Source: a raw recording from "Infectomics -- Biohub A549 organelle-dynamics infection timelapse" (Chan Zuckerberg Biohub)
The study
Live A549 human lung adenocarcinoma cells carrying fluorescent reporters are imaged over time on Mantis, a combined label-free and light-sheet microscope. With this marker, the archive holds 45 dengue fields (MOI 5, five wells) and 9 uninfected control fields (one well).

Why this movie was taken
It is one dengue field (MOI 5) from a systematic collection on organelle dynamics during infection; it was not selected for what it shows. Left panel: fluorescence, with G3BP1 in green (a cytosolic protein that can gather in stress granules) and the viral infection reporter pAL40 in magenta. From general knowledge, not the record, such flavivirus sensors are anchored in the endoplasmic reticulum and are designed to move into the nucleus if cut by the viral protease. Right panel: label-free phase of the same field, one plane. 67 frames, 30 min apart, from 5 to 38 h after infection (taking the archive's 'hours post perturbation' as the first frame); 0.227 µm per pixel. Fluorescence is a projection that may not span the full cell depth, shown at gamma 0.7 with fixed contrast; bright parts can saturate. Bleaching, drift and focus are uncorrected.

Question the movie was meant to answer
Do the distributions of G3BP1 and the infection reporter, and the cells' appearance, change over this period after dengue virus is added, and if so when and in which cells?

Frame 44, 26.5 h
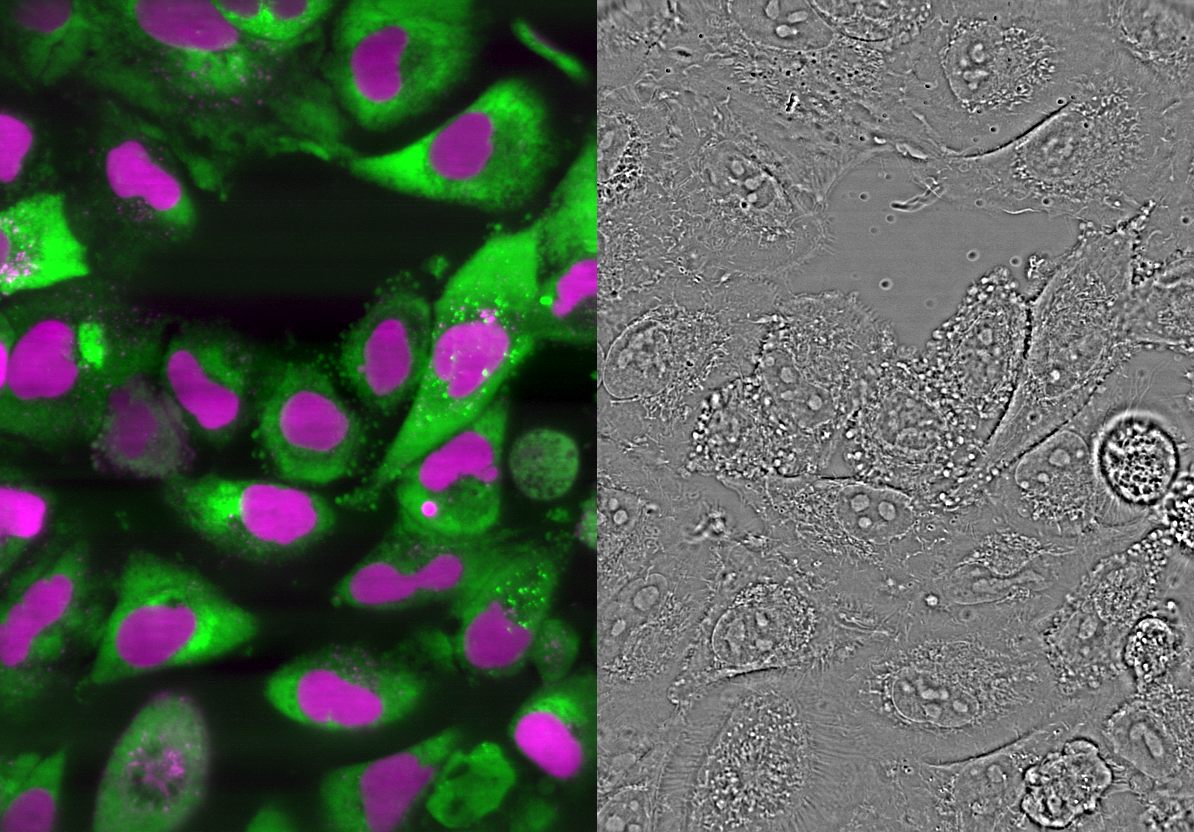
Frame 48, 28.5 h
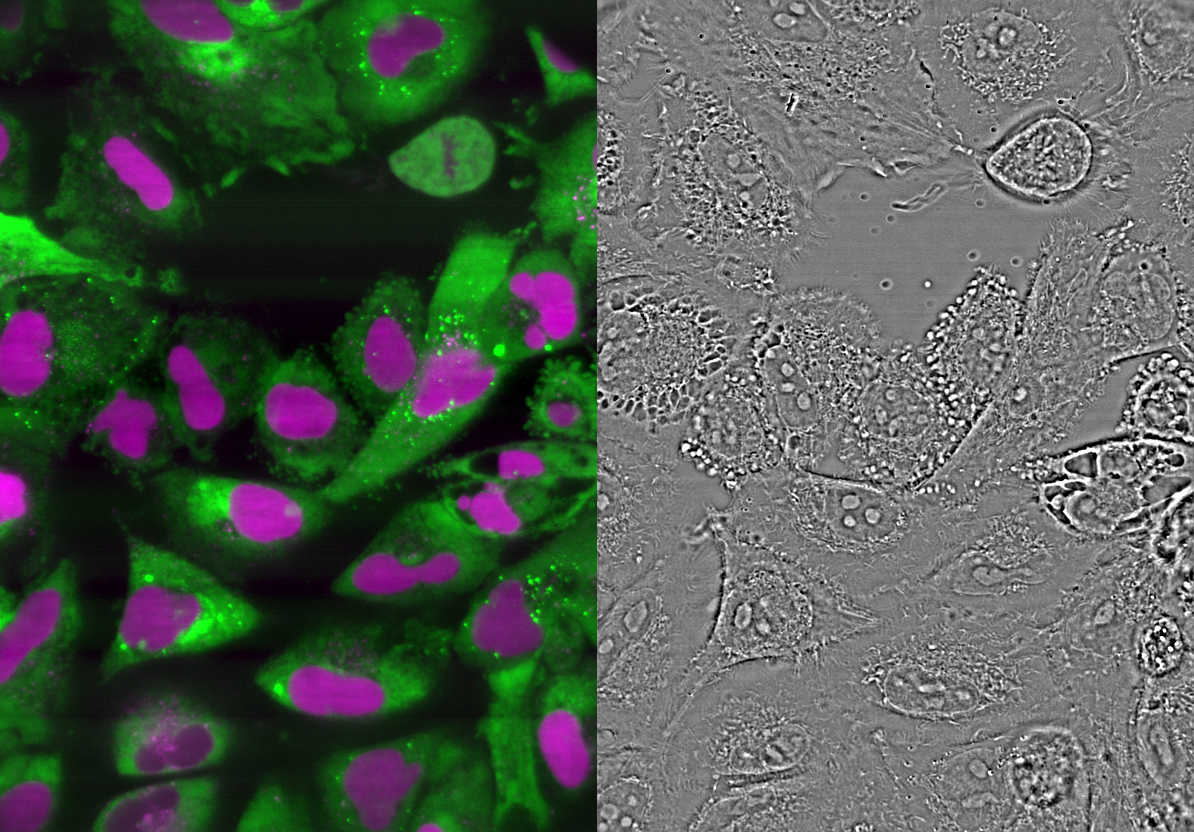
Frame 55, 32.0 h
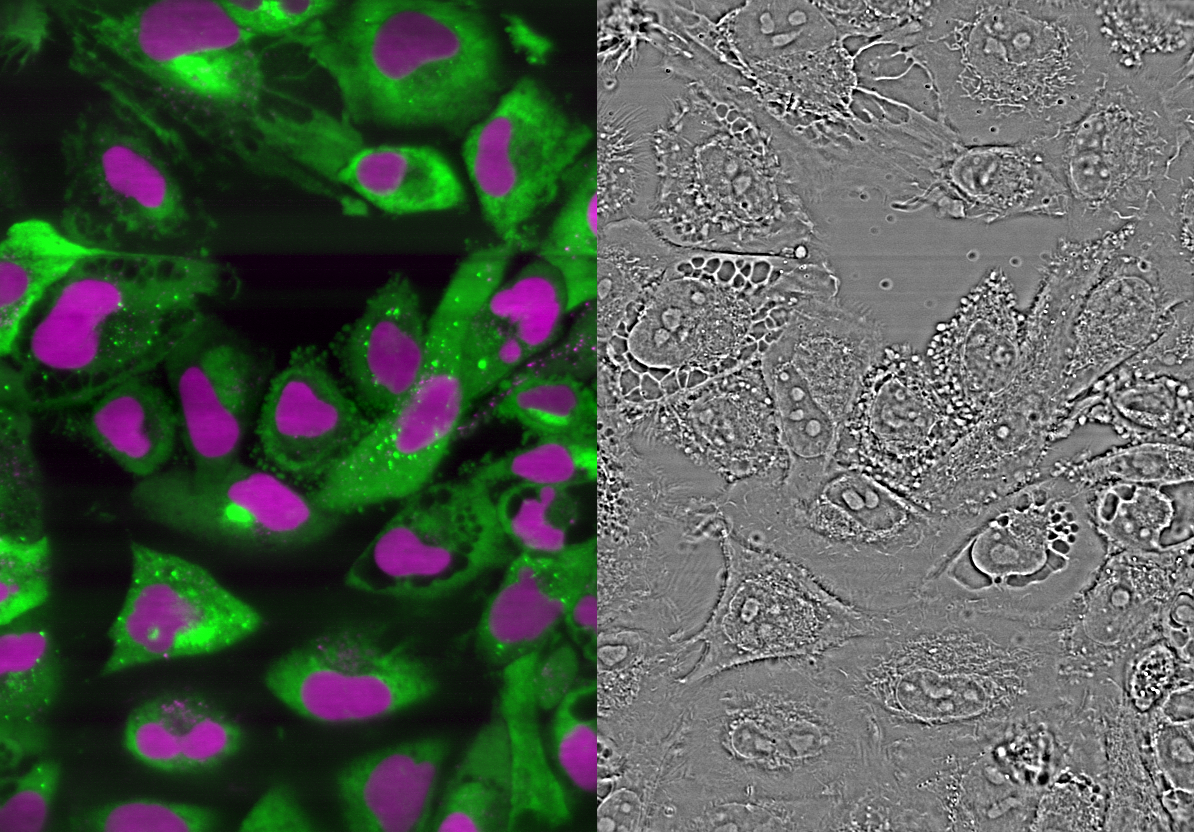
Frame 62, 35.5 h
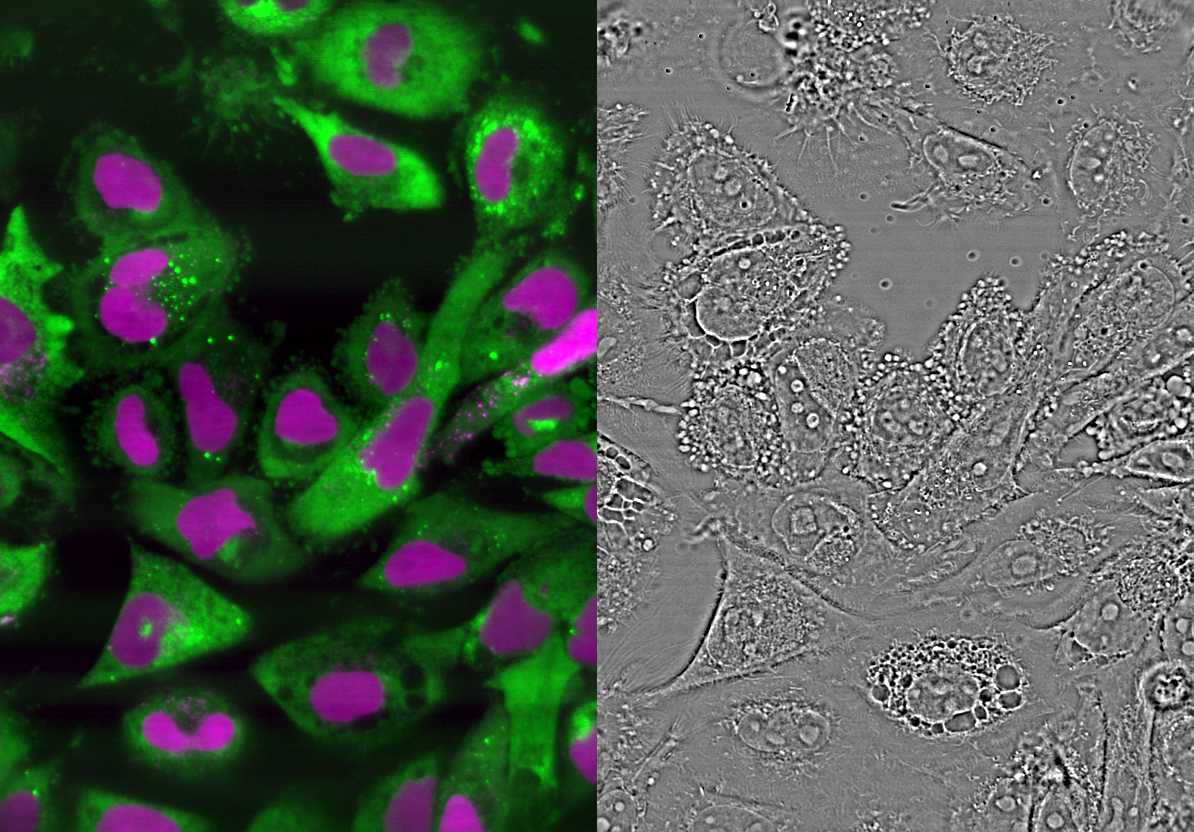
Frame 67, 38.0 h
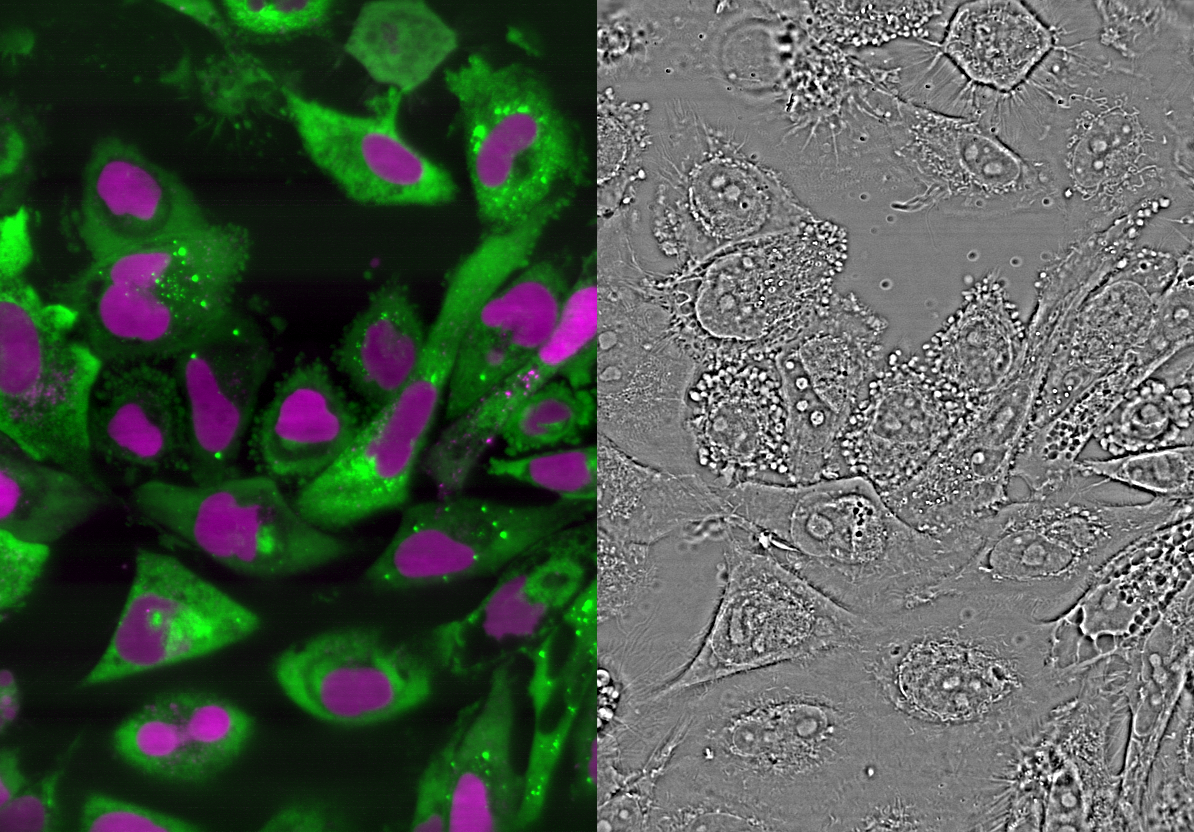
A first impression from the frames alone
G3BP1-positive inclusion inside the reporter-filled nuclear outline, lasting hours in one cell. Seen: G3BP1 is otherwise excluded from interphase nuclei. In the triangular cell, small G3BP1 spots appear at the lower nuclear edge at about 28.5-30 h. By 32-33 h a single reporter-poor, G3BP1-bright spot sits well inside the nuclear outline, and it stays there to 38 h. The upper central daughter shows a shorter-lived pale inclusion at about 27.5-30 h. The notes do not mention either. Inference: a cytoplasmic finger or tunnel may be pushed into or trapped in the nucleus (nucleoplasmic reticulum), a G3BP1 condensate may be engulfed by a folding envelope, or a true intranuclear condensate may have formed. A granule lying above or below the nucleus is the main alternative, but the matching loss of reporter argues for displaced nucleoplasm. In the triangular cell it follows vacuolation, and in the other cell it accompanies the juxtanuclear G3BP1 body.

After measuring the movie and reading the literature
Cytoplasm probably dents two nuclei in dengue-treated cells
In one dengue-treated field, two cell nuclei gained a spot bright in the cytosolic protein G3BP1 and poorer in nuclear reporter; in one, the spot began at the nuclear edge, moved about 5 µm inwards and lasted to the end, most likely as cytoplasm denting the nucleus, which smaller pockets in uninfected cells also appear to do.

What the data cannot decide comes first: the movie is a projection, with no depth and no envelope marker, so a tunnel, a dent and a closed inclusion cannot be told apart. A projection could by itself make overlying cytoplasm look intranuclear; it would not by itself remove reporter.

The observation is real in 2 of 2 nuclei named. In the triangular cell, soon after its vacuoles vanish, a G3BP1-filled notch appears at the lower nuclear edge at 27.5-28 h. It lies 0.8-0.9 µm inside at first, 2.7 µm at 31 h and 5.0 µm at 32.5 h, and stays 3-5 µm deep to 38 h. Reporter in its core is 0.84-0.86 of the surrounding nucleus while it moves in and 0.39-0.41 at the end. In the central cell a paler inclusion appears between two frames at 27.5 h with reporter at 0.73, forms a bay at the edge at 28.5 h, is enclosed at 29.5-30 h and gone by 31 h.

Inward movement from the edge, a cytosolic protein gained and a nuclear one reduced fit cytoplasm denting the nucleus. Some measurements weaken this: at 28-28.5 h the central reporter is only 6-9% down and its outline nearly intact, so overlying cytoplasm suffices there, and the two channels anticorrelate only moderately (r = -0.53 and -0.22). The case is stronger for the triangular nucleus.

A role for dengue is untested. Smaller G3BP1-positive pockets occur in 3 of 3 uninfected movies examined, one visible for about ten frames, and in A2 and B2 dengue cells at the start of filming, before the reporter fills the nucleus. In 0 of 3 other dengue movies did a detector that recovers both reference nuclei find a comparable bright inclusion, and it cannot be applied to controls. I first read the two pockets as unusually rich in G3BP1, but neither exceeds the brightest cytoplasm of its surroundings, where saturation also limits the comparison. A trapped condensate is therefore not needed.

No paper accompanies the data. The nearest paper I opened, PMC9243388, describes dynamic, cytoplasm-cored nuclear invaginations with pushing from outside as one cause. Eight searches gave no report of G3BP1-filled ones in flavivirus infection, which is weak evidence of novelty. What remains is one clear live record of such a pocket forming, in one cell. Z-stacks with lamin, and counts in controls, would settle the rest.

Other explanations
1) Cytoplasm or a granule above or below an undeformed nucleus: about 0.12 for the triangular cell, 0.3 for the central one. For: projection only; relative reporter 0.84-0.86 during entry and 0.91-0.94 at central frames 47-48. Against: reporter 0.39-0.41 at the end (triangular) and 0.73 at frame 46 (central), which overlay alone does not explain.
2) G3BP1 condensate lodged in a pocket rather than plain cytosol: about 0.2. For: the triangular spot brightens, and puncta appear in that cell from frame 46. Against: the core never exceeds the brightest cytoplasm.
3) True condensate in nucleoplasm: about 0.06. For: the first central frame is already deep. Against: edge entry, reporter exclusion.
4) Pinched-off cytoplasm: about 0.1 (triangular, after frame 54); no connection is visible, none is excluded.
5) Drift, bleaching or saturation as the whole cause: under 0.02; the change is local and opposite in the two channels, though saturation limits brightness ratios. Rival 2 is a subtype of the best explanation, not an exclusive alternative.

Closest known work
NEAREST OPENED: PMC9243388 (passages read), review of nucleoplasmic reticulum and nuclear folds. Same: dynamic, cytoplasm-cored invaginations in many cultured and tumour cells, seen live; 'pushing in' by outside force; virus-associated cases. Differs: no G3BP1 in the passages read; asking for flavivirus, Zika, dengue and A549 returned no passage naming them. LEFT AS NEW: only a live record of one G3BP1-filled notch moving inwards over hours in a reporter-filled nucleus.
PMC9640912 (passages read): ER-anchored dengue protease reporter entering the nucleus from about 8 h; no nuclear inclusions in the passages read.
PMC2593798 (abstract only): juxtanuclear huntingtin aggregates focally distort the envelope; different protein and disease.
PMC6657421 (opening only): whether inclusions that look intranuclear lie in clefts; TDP-43.
PMC11998503 (abstract only): pseudorabies IE180 draws G3BPs into the nucleus; a herpesvirus, a different mechanism.
PMC7354628 (abstract only): dengue and Zika protease damage nucleoporins; no invagination in the abstract.

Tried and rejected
Enrichment: with a local-annulus estimate, target pockets held 1.6-2.5 times the cytoplasmic G3BP1 and control pockets 0.45-0.65, one diffuse 1.08. I no longer use this as evidence of a distinct class: the annulus can include background and nucleus, some of the 8 control measurements are repeats of a nucleus, the choice was by eye and unblinded, and against the brightest cytoplasm neither target is enriched. The median cytoplasm in a check is likewise diluted by background and was not used.
A first green-only detector was cut off by the time limit (its montage failed) and rerun. It is noisy, with most of 48 control and 56 dengue tracks being blebs or gaps, and it missed the central inclusion; no rates are taken from it. The reporter-hole detector otherwise found mainly cytoplasm between nuclear lobes. Some a check maxima (frames 49-50, 58-59, 61) belong to nearby cytoplasm and were not used.

